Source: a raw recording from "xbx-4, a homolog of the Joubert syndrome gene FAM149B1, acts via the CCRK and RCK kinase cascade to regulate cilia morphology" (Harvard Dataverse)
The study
XBX-4 is the worm homolog of the Joubert syndrome protein FAM149B1. The authors filmed GFP-tagged XBX-4 in sensory cilia of live wild-type worms and dyf-18 mutants (DYF-18 is the worm CCRK kinase), in AWA, amphid and phasmid neurons.

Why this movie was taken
It is one of several wild-type AWA recordings in a collection made for kymographs and particle velocity measurements. All deposited recordings are included, also those filed as not moving or discarded, so movement should not be assumed. The view is a live head, imaged at the cilia of the AWA olfactory neuron. Grey is XBX-4::GFP (488 nm, one channel), expressed from a gpa-4-derived AWA promoter (promoter and tag order inferred from the file name); dendrites and tissue autofluorescence may also appear. Single plane, so structures out of focus are missed; 213 frames, 0.301 s apart, 0 to 63.8 s; 512 x 512 px, 0.133 µm per pixel. No stimulus is recorded; age, immobilisation and orientation are unknown. Lightly smoothed, fixed contrast (gamma 0.64; brightest spots may clip), no bleach correction. Probably motion-aligned: shifting black edges and whole-image jumps or rotations can be artefacts.

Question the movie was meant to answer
Where is XBX-4::GFP in wild-type AWA cilia, and does any of the signal move along them during the recording?

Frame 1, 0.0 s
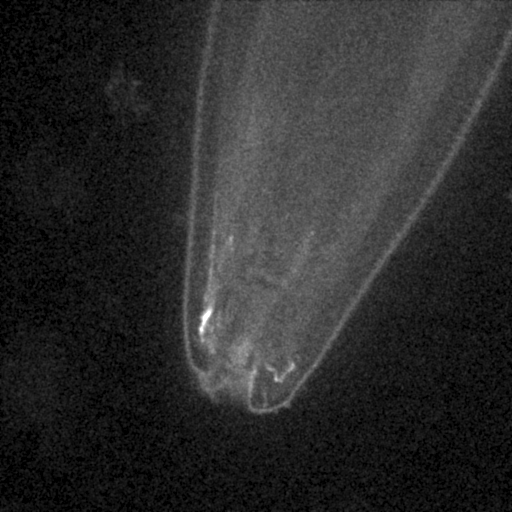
The two AWA olfactory neurons each send a dendrite to the nose, where it ends in a cilium enclosed by the amphid sheath glia rather than exposed through the pore. In electron microscopy, this cilium has one short stalk that splits into as many as 80 fine branches, with varying microtubule content, which spread from the lateral lip into the neighbouring dorsal and ventral lips (PMC3965213). Its large membrane area carries odorant receptors such as ODR-10, which detects diacetyl. Because cilia depend on protein from the cell, intraflagellar transport (IFT) motors carry cargo from the ciliary base outward and back. The vertebrate relative of XBX-4 is linked to Joubert syndrome, a ciliopathy, and DYF-18 belongs to a kinase pathway that shapes cilia and IFT. The recording asks whether XBX-4 rides along the cilium or stays in place.

At the start, XBX-4::GFP is strongly concentrated in a short, slightly bent segment a few micrometres long, at the end of a faintly labelled process that is probably the AWA dendrite. This segment is probably the ciliary base and stalk; weaker signal continues toward the lips and may be distal branches. A kinked thread in the opposite lip could be a branch of either AWA cilium or autofluorescent cuticle, like the head outline. Enrichment at one site could reflect anchoring or steady exchange, and a single frame cannot separate these.

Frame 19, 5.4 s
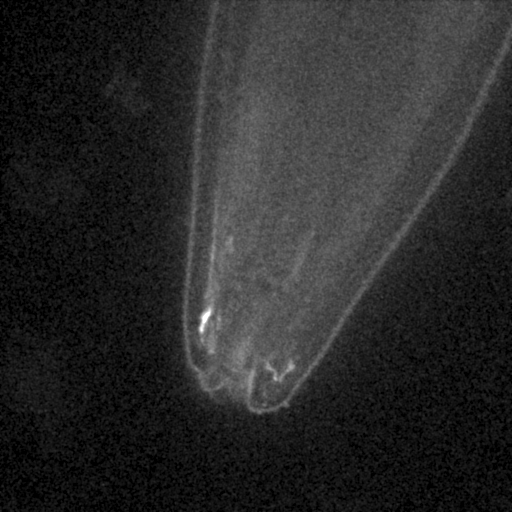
XBX-4 stays concentrated in the same short segment at the end of the dendrite, and no particle can be followed leaving it in either direction. In other worm cilia, IFT motors travel at roughly 0.5 to 1.5 µm/s, so a carried particle could cross this segment of about 4 µm within the interval. In AWA itself, a tagged IFT protein was seen moving only in the primary stalk and very rarely in the fine branches (PMC11593760), so the bright segment is where transport would be expected. A stable overall pattern fits a pool anchored at the ciliary base and stalk, but also one whose molecules exchange continuously; small moving loads could be hidden inside a signal this bright.

A bead at the segment's distal tip, a faint strand parallel to the segment and a tail toward the lips are all present from the first seconds and stay in place. The strand and tail could be AWA branches carrying less XBX-4; their small changes in sharpness are no larger than the frame-to-frame noise, so they do not show XBX-4 entering them. The kinked thread in the opposite lip keeps its shape, so its identity remains open.

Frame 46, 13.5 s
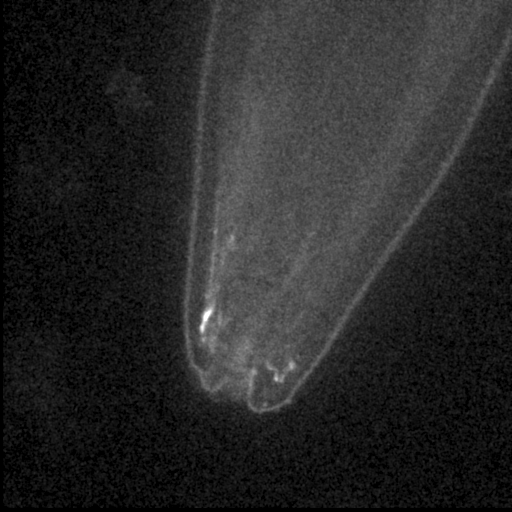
XBX-4 remains concentrated at the dendrite's end, in the presumed ciliary base and stalk, and the segment neither lengthens toward the lips nor spreads back into the dendrite. Holding this pattern for 13.5 s favours a persistent local binding site or a balance between delivery and removal. Because its brightest part clips, modest gains or losses there would not show.

Just beyond the segment, a small XBX-4 bead is especially clear around 9.6 s and again at 13.5 s, but it sits in the same place each time and does not advance. That fits a local accumulation or a bend in a cilium branch better than passing cargo, with slight focus changes and noise altering how sharply it stands out. Beside the dendrite, a spot about 9 µm behind the segment also stays put. It forms the brightest part of a faint oblique streak running down toward the dendrite, so it is more likely part of a thin process or autofluorescent tissue than a stalled vesicle. In the opposite lip, the kinked thread keeps its bends, so any XBX-4 there is not visibly travelling either.

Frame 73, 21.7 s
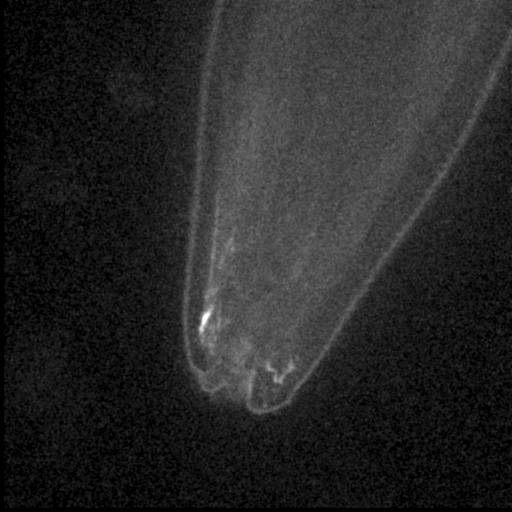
XBX-4 holds its position in the presumed ciliary base and stalk, with the bright segment keeping its bend and place at the end of the dendrite through 21.7 s. Its bright length has shrunk slightly, by a few tenths of a micrometre since the start, while the surrounding tissue has also faded by about a tenth, so bleaching could account for this without XBX-4 leaving. That extends the case for a locally retained pool, though molecules may still be exchanging within it.

The bead beyond the segment persists without advancing. On the inner side of the parallel strand, a faint slanting arm begins to stand out between about 17 and 22 s. It emerges in place rather than growing from the bright segment, and the body-wall outline is losing sharpness over the same period, so another AWA branch is probably drifting into focus. At typical worm IFT speeds a particle would move less than half a micrometre between frames, so a bright one should leave a continuous trail. None appears, but dim loads are not excluded.

The oblique streak beside the dendrite keeps its place, as expected of a fixed process.

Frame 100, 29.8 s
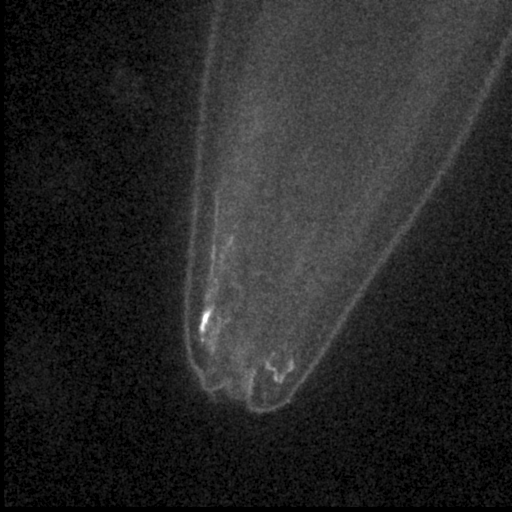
XBX-4 remains held in the presumed ciliary base and stalk at 29.8 s, with the bright segment keeping its position and bend and the dendrite no brighter than before. About half a minute of this makes a brief pause in bulk movement an unlikely explanation, though retained and exchanging molecules would still look alike. Beside the segment, the parallel strand weakens slowly while the slanting inner arm stays visible, so more of a forked structure is now seen. This gradual exchange of one fine structure for another fits branches at different depths passing through focus; XBX-4 redistributing between branches could look similar, but no front moves along either one.

At the segment's distal tip, the small bead remains where it was rather than advancing toward the lips. It is probably a local XBX-4 accumulation or a bend in a fine branch, not a travelling IFT particle.

The oblique streak behind the segment now looks thinner and slants toward the dendrite. That favours a fine process over a stalled vesicle, but its join with the dendrite and its cell of origin are unresolved.

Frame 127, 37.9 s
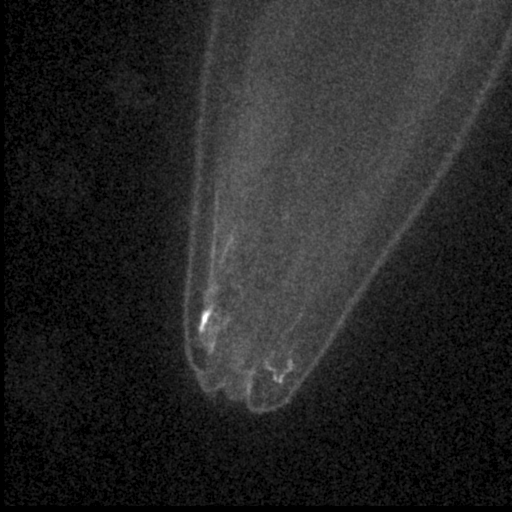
XBX-4 is still retained in the presumed ciliary base and stalk, now for about 38 s. The bright segment keeps its place and slant, without net spread into the dendrite or toward the lips, while its bright length continues to shorten slightly as the whole head fades. Beside it, the fine architecture becomes clearer: a forked strand is distinct at 35.2 s, and over 32-38 s a thin arch takes shape between the segment and the fork, enclosing a small dark gap. At 37.9 s itself the fork is only a haze, within the noise of single frames. A fork fits AWA's branched cilium. It emerges without an advancing front, so slow movement through focus explains it better than XBX-4 flowing in. The small bead at the segment's tip dims over this interval but stays in place, which again fits a fixed accumulation or branch bend rather than departing cargo.

On the opposite side, a thin process about 5 µm long becomes visible, clearest at 37.9 s, running obliquely toward the kinked thread and ending a few micrometres short of it. It is probably a neuronal process entering the focal plane, not one newly filling with XBX-4. If it belongs to the second AWA, the thread is more likely that neuron's cilium than cuticle, but no join is visible. The oblique streak beside the first dendrite is now straighter and converges on it, further supporting a fine process.

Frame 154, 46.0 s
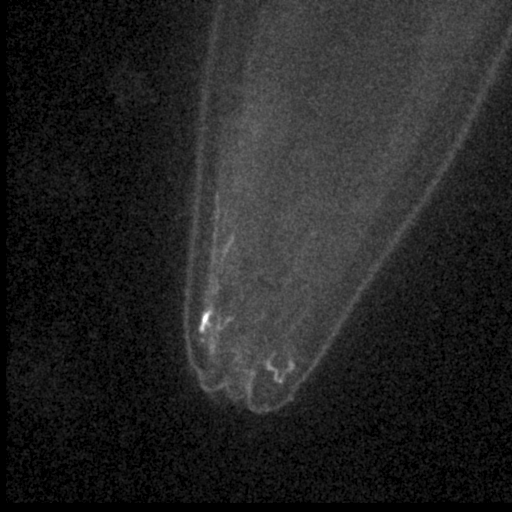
XBX-4 stays in the presumed ciliary base and stalk through 46 s, with no net spread in either direction, while the fine architecture beside it remains in view. On the inner side of the bright segment, the thin forked strand, nearly 3 µm across, is recognisable throughout and especially crisp around 46 s, with an arch linking it toward the segment. A fork fits the branched AWA cilium, so this is probably a set of side branches carrying a little XBX-4. It shows along its whole length without an advancing front, and the body-wall outline keeps losing sharpness, so a slow focus shift is likelier than XBX-4 flowing in.

The small bead just beyond the segment's tip shows again in single frames by 46.0 s, in the same spot as before, which supports a fixed accumulation or bend over departing cargo.

In the opposite lip, the kinked thread keeps its bends while its inner arm extends a little further back into view. The oblique process behind it is faint but still present. Their different depths probably explain these changes, and no join between them is visible, so assignment of either to the second AWA remains tentative.

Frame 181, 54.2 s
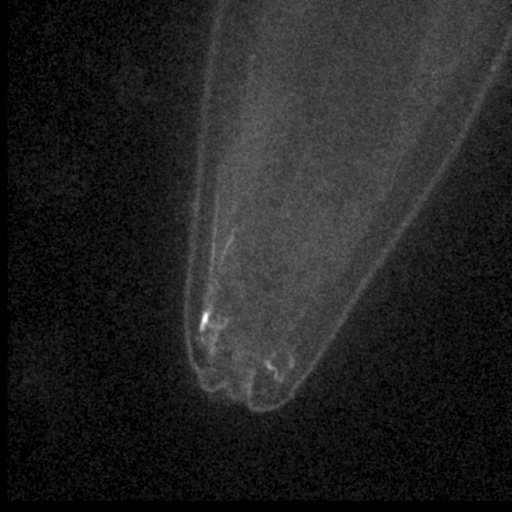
XBX-4 remains in the presumed ciliary base and stalk at 54.2 s, and the bright segment keeps its slant and its place at the dendrite's end. No bead can be followed out of it toward the lips. The segment has lost a fifth to a quarter of its signal since the start, about as much as the surrounding tissue, so bleaching could explain the loss; any exchange of XBX-4 must be close to balanced, or too small to show beside so bright a pool.

The dendrite gives the one hint of movement: from about 48 s a faint brightening seems to drift backward along it, starting some 5 µm behind the segment, at about 0.9 µm/s. It could be a dim vesicle or other load carrying XBX-4 toward the cell body. A single track this close to the noise could also be chance or the dendrite flexing through focus, and it cannot be traced back to the cilium.

The forked inner strand and its arch persist beside the segment, looking hazier only momentarily at 54.2 s. The oblique streak can be traced for about 6 µm, converging on the dendrite, which strengthens the case for a thin process, although a true join is still not resolved. In the opposite lip, the outer arm of the kinked thread weakens and at 54.2 s briefly seems detached, probably because its lower part lies slightly out of focus.

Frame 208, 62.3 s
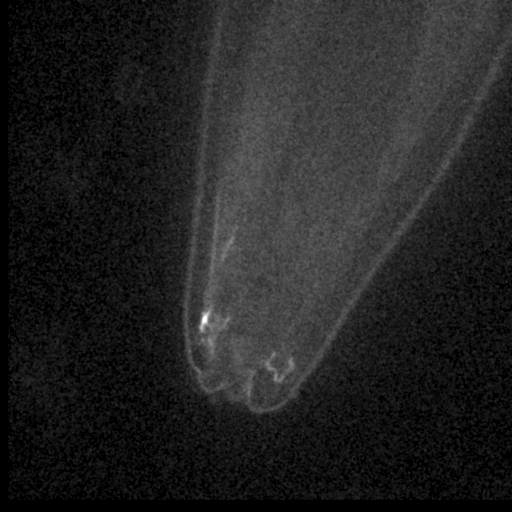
XBX-4 ends this interval as it began the movie, concentrated in the presumed ciliary base and stalk, with the bright segment fixed at the dendrite's end at 62.3 s and no bead traceable from it toward the lips. The faint brightening on the dendrite continues backward for only about another second before it is lost, and no second one follows, so it gives no evidence of regular traffic. Over about a minute, this AWA neuron shows stable XBX-4 enrichment without clearly resolved transport. Tethering and balanced exchange would look the same here, and bleaching and recovery of the segment would help separate them.

The forked inner strand and the arch beside it are both present throughout, forming a small ring with two arms; which part looks sharpest varies from frame to frame. Their persistence in one place supports fine branches rather than XBX-4 leaving and re-entering.

In the opposite lip, the two arms join through a low bend into one crown-shaped thread nearly 4 µm wide, though its outer limb is now weaker than its inner one. This contorted shape makes an AWA cilium branch likelier than cuticle. In other work, branches of a single AWA cilium spread into neighbouring lips (PMC3965213), so it could belong to either AWA neuron; its base and dendrite remain unseen.

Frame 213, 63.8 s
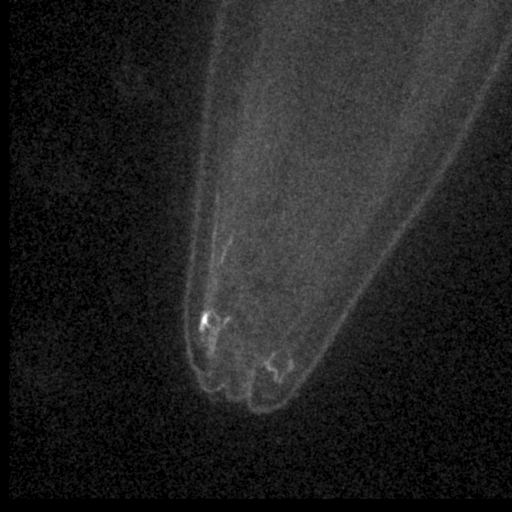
XBX-4 stays concentrated in the presumed ciliary base and stalk to the end of the recording, and the branching beside it is still easy to read. The thin arch joins the dendrite-side end of the bright segment to the forked inner strand, enclosing a dark gap roughly 1-2 µm across, and the fainter tail runs from the fork toward the lips. Loop and fork are therefore probably parts of one structure. The apparent join makes the strand likelier to be a branch of this AWA cilium than a separate neighbouring process. Because AWA branches normally arise beyond the stalk (PMC3965213), an arch meeting its basal end may be a branch folded back over it, or simple overlap in one plane.

The arch is not new in these last frames; it looks sharp at 63.8 s without any front advancing along it, so it does not signal arriving XBX-4. At typical IFT speeds, a particle would move about 0.75-2 µm in this interval, yet none can be tracked. XBX-4 thus looks stably enriched here, with weak, small or fast-exchanging transport still possible.

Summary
The AWA olfactory neurons gather odours through branched cilia at their dendrite endings, which depend on delivery from the cell body. XBX-4::GFP is concentrated from 0.0 s in a slanted segment at one dendrite's end, probably the ciliary base and stalk, with weaker signal along the dendrite and toward the lips. This enrichment lasts to 63.8 s. The bright stretch shortens gradually, from roughly 3.5-4 µm to 2.5-3 µm, and loses about a quarter of its signal. Surrounding tissue fades by the same fraction, so bleaching, helped by slow focus drift, could explain this; modest local loss of XBX-4 is possible.

Beside this segment, a strand and tail are present from the start. A slanting arm appears from about 17-22 s, and by 32-38 s a fork and arch can be seen that persist to the end, probably cilium branches coming into focus. The opposite lip's kinked thread keeps one crown-like shape throughout, apart from a momentary gap at 54.2 s, and is probably a branch of one of the AWA cilia. Retention or balanced exchange could maintain these patterns.

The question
The movie answers partly. XBX-4 is enriched at the end of one AWA dendrite, probably in the ciliary base and stalk, and more weakly in probable branches; 0.0, 13.5, 37.9, 54.2 and 63.8 s all show this. No ciliary marker confirms the compartment.

Following the signal through all 213 frames along the segment, branches and dendrite gives no convincing XBX-4 particle moving in the cilium. The bead at the segment's tip stays in one place from 0.0 s, fitting a fixed accumulation or branch bend. One faint brightening may drift back along the dendrite at about 0.9 µm/s (48-55 s), but it is barely above noise and cannot be traced to the cilium. The same approach reveals obvious directed movement in one dyf-18 mutant recording, where XBX-4::GFP streams along a thin process at about 1 µm/s, so the tagged protein can be seen to travel when loads are bright. Here the cilium is short and bent, its pool clips, and loads much dimmer than the dendrite's own signal would be missed. In AWA, a tagged IFT protein was seen moving in the stalk and very rarely in branches (PMC11593760), exactly where this pool is brightest. Directed movement in the cilium is therefore undetected, not excluded.

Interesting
First, XBX-4 may extend into AWA's fine branches, since the fork and arch lie beside the bright segment (32-63.8 s). It could act near receptor-bearing membrane as well as at the base. Moderate confidence; test with z-stacks and markers for AWA membrane, ciliary base and axoneme.

Second, the two sides carry unequal XBX-4: one has a bright segment, the other only a thin, crown-shaped thread. AWA branches spread into neighbouring lips (PMC3965213), and other wild-type recordings here also show fine threads around the lips, so the thread could be distal branches of either cilium. Depth is the likeliest reason for the imbalance, and confidence in a real left-right difference is low; test by measuring both whole cilia in many worms, in known orientations.

Third, a thin oblique process about 6 µm long converges on the labelled dendrite throughout, at first seen mainly as a bright spot and later as a line. It could be a dendrite side process, or a neighbouring neuron reached by promoter leakage. Fairly confident that it is a process, but not of its cell; test with an AWA-specific membrane marker and markers for other amphid neurons.

